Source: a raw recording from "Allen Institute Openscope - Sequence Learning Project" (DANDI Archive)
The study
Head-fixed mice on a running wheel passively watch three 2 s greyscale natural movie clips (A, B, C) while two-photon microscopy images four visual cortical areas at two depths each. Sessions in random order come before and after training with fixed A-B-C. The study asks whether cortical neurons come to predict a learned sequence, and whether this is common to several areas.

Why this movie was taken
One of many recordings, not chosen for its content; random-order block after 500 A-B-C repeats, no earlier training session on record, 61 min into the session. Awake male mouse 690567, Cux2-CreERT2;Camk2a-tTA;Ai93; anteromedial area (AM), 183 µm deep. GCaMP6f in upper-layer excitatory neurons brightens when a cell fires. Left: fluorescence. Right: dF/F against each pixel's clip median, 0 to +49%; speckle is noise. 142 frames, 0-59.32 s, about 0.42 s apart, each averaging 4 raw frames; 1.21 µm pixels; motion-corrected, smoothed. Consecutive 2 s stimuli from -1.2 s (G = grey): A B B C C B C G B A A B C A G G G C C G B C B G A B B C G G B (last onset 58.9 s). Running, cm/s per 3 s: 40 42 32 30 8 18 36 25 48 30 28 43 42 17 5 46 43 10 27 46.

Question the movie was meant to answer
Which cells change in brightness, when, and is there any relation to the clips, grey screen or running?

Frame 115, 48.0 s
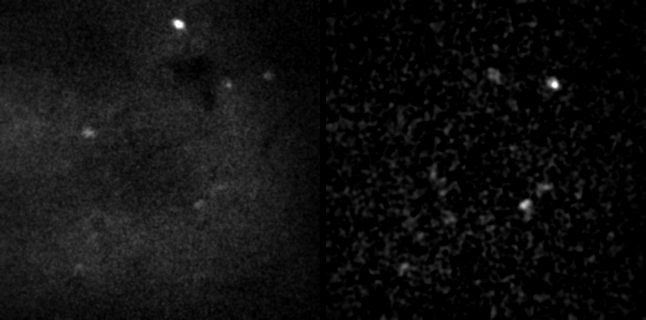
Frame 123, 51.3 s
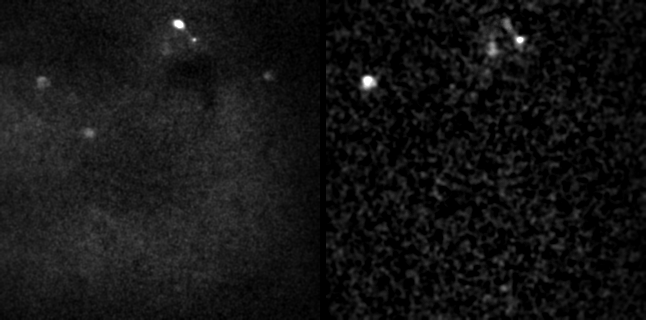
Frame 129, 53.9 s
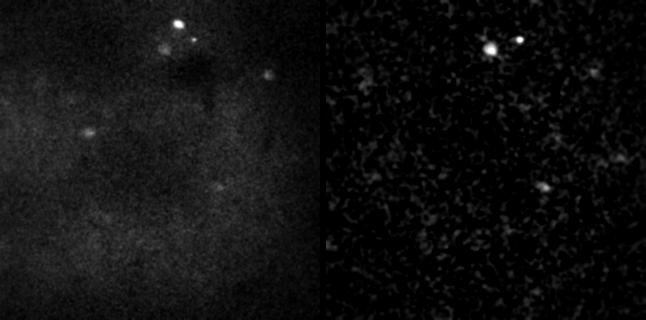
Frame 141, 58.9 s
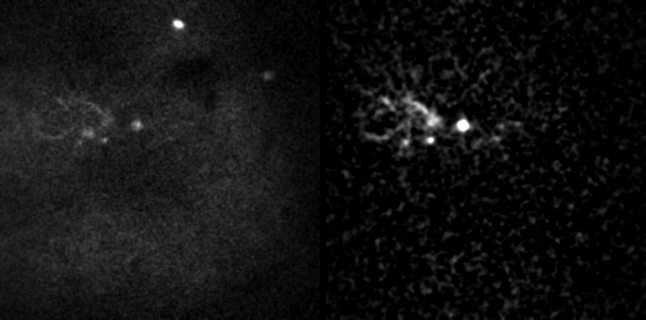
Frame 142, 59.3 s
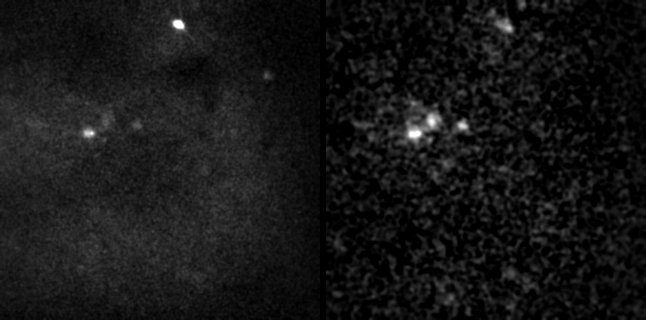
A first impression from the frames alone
Dendritic calcium lights up one frame before the mid-left soma does. Seen: at 58.9 s curved branches, two compact spots and the cell up and right are bright while the mid-left soma changes little. At 59.3 s the branches and spots are gone and the mid-left soma is the strongest dF/F signal. The top cell's dendrites usually light together with its soma, so this order is unusual here. Known: dendrites can generate local or plateau calcium events, and thin processes load and clear faster than somata. Inference: a dendritic event preceding or driving somatic firing, or two neighbours firing in turn. A brief focal shift during fast running is a serious rival. The central cell keeps its lateral position but dims sharply in the same step, which fits either axial motion or its own decay.

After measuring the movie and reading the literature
Bright branches probably belong to a different neuron
A spray of dendrites lit up about 0.4 seconds before a nearby nerve cell body, but on later days that cell's own dendrites ran elsewhere and never lit first (0 of 9 firing onsets), so two neighbouring cells probably fired one after the other.

The first reader saw dendrites brighten around a mid-left cell body one frame before the body did. The order is real, once, in the last two frames: branches reach 431 units in frame 141 against an SD of 17, with the soma at baseline, and the soma rises about 20 SD in frame 142. The branches fade to roughly a third rather than vanish, and the blob up and right does not fade (2093, 2101).

Who owns the branches? In this movie the mid-left cell was almost silent until frame 142, so correlation cannot say. The same field was recorded in the same mouse three and seven days later, where the cell fires often and its own neurites can be mapped. The two maps predict each other, but not the frame-141 arbor. With distance fall-off removed, frame 141 matches the map no better than rotated copies (41% as good), while 8 of 9 onset frames in the other sessions match. The mapped left process is dark in frame 141 and visible in frame 142 with its soma. Using dendrite masks from the other session, dendrites lead in 0 of 9 onsets.

One result cuts the other way. Frame 142, when the cell is plainly active, also fails the whole-map test (28%); only the left process was picked out, in a box placed after viewing. The later planes differ somewhat (static match 0.78-0.84), so the map may miss branches visible here. I therefore hold the two-cell reading at about 78%, not higher.

A focus jump is unlikely. Steady cells and background are normal, and frames 141-142 do not move toward either other-session plane, in a test that separates real frames of one such plane clearly (+0.138 against -0.122). A jump of a single raw frame, or in an unsampled direction, cannot be ruled out.

Averaging four raw frames hides order within 0.42 s, and the excerpt ends one frame after the arbor, so the sequence is seen at one step only. It does not by itself create the arbor.

Ownership by the up-right blob is inference. It holds its signal (0.94) while branches drop (0.38), much as the top cell's soma and dendrites do in 3 of 3 events, though that soma saturates; the orientation test failed one of two controls.

What is seen: one arbor, then one soma. What is untested: which cell owns the arbor, and any causal link. Neighbouring dendrites producing misassigned activity is a known pitfall (PMC8815790; PMC6974354). The record says nothing on this, and no source paper was found. Nothing new remains.

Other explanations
1. Dendritic event in the mid-left cell before its soma fires: about 12%. For: branches surround the soma, which rises next; later-session planes may miss these branches. Against: checks as above; dendrites lead in 0 of 9 onsets.
2. Brief axial shift exposing another plane: about 6%. For: fast running (46 cm/s mean in the last 3 s). Against: steady cells and centroid normal; no move toward either other-session plane, with a control that separates planes by about 0.26, near 20 SD. Shifts in directions not sampled by those planes, or lasting one raw frame, are not excluded.
3. Slow somatic indicator kinetics within one cell: about 4%. Somata load slower than thin processes (PMC6974354), but here soma rises in the same averaged frame as dendrites in 9 of 9 onsets of this cell or before it and in 3 of 3 of the top cell.
4. Noise or saturation: not credible (about 25 SD; mid-left saturation 0 px at 141, 1 px at 142).

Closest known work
PMC8815790 (opened, passages), nearest: neighbouring cells and dendrites give a neuron false transients, recognised because their spatial profile does not match the cell. Same: proximity misassigns a source and the footprint corrects it. Different: a trace-unmixing method; it does not treat apparent dendrite-before-soma order.
PMC6974354 (opened, passages): V1 layer 5; 1.4% of tuft events lacked a somatic event, somatic kinetics slower than dendritic, overlapping dendrites and movement named as sources of false local signals. Different: layer 5 tufts, GCaMP6s.
PMC6821494 (abstract only): most dendritic transients coincide with global events.
What is left as new: nothing beyond one worked example of this pitfall.

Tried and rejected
Branch-orientation convergence: favours the up-right blob, but 1 of 2 controls failed (frame 33 best centre (54,228), not the soma at (24,178)). Raw map correlation of 0.219 at frame 141 seemed to favour the mid-left cell as owner; it fell to 0.013 once distance fall-off was removed. Within-movie correlation was uninformative because the mid-left soma was nearly silent until frame 142. First dendrite-timing check used masks selected by zero-lag correlation with the same soma, which is partly circular; repeated with masks from the other session and a fixed onset rule, result unchanged, 0 of 9. In that rerun 1 of 9 onsets (rec_16015478 frame 44) failed to match the map (38%).

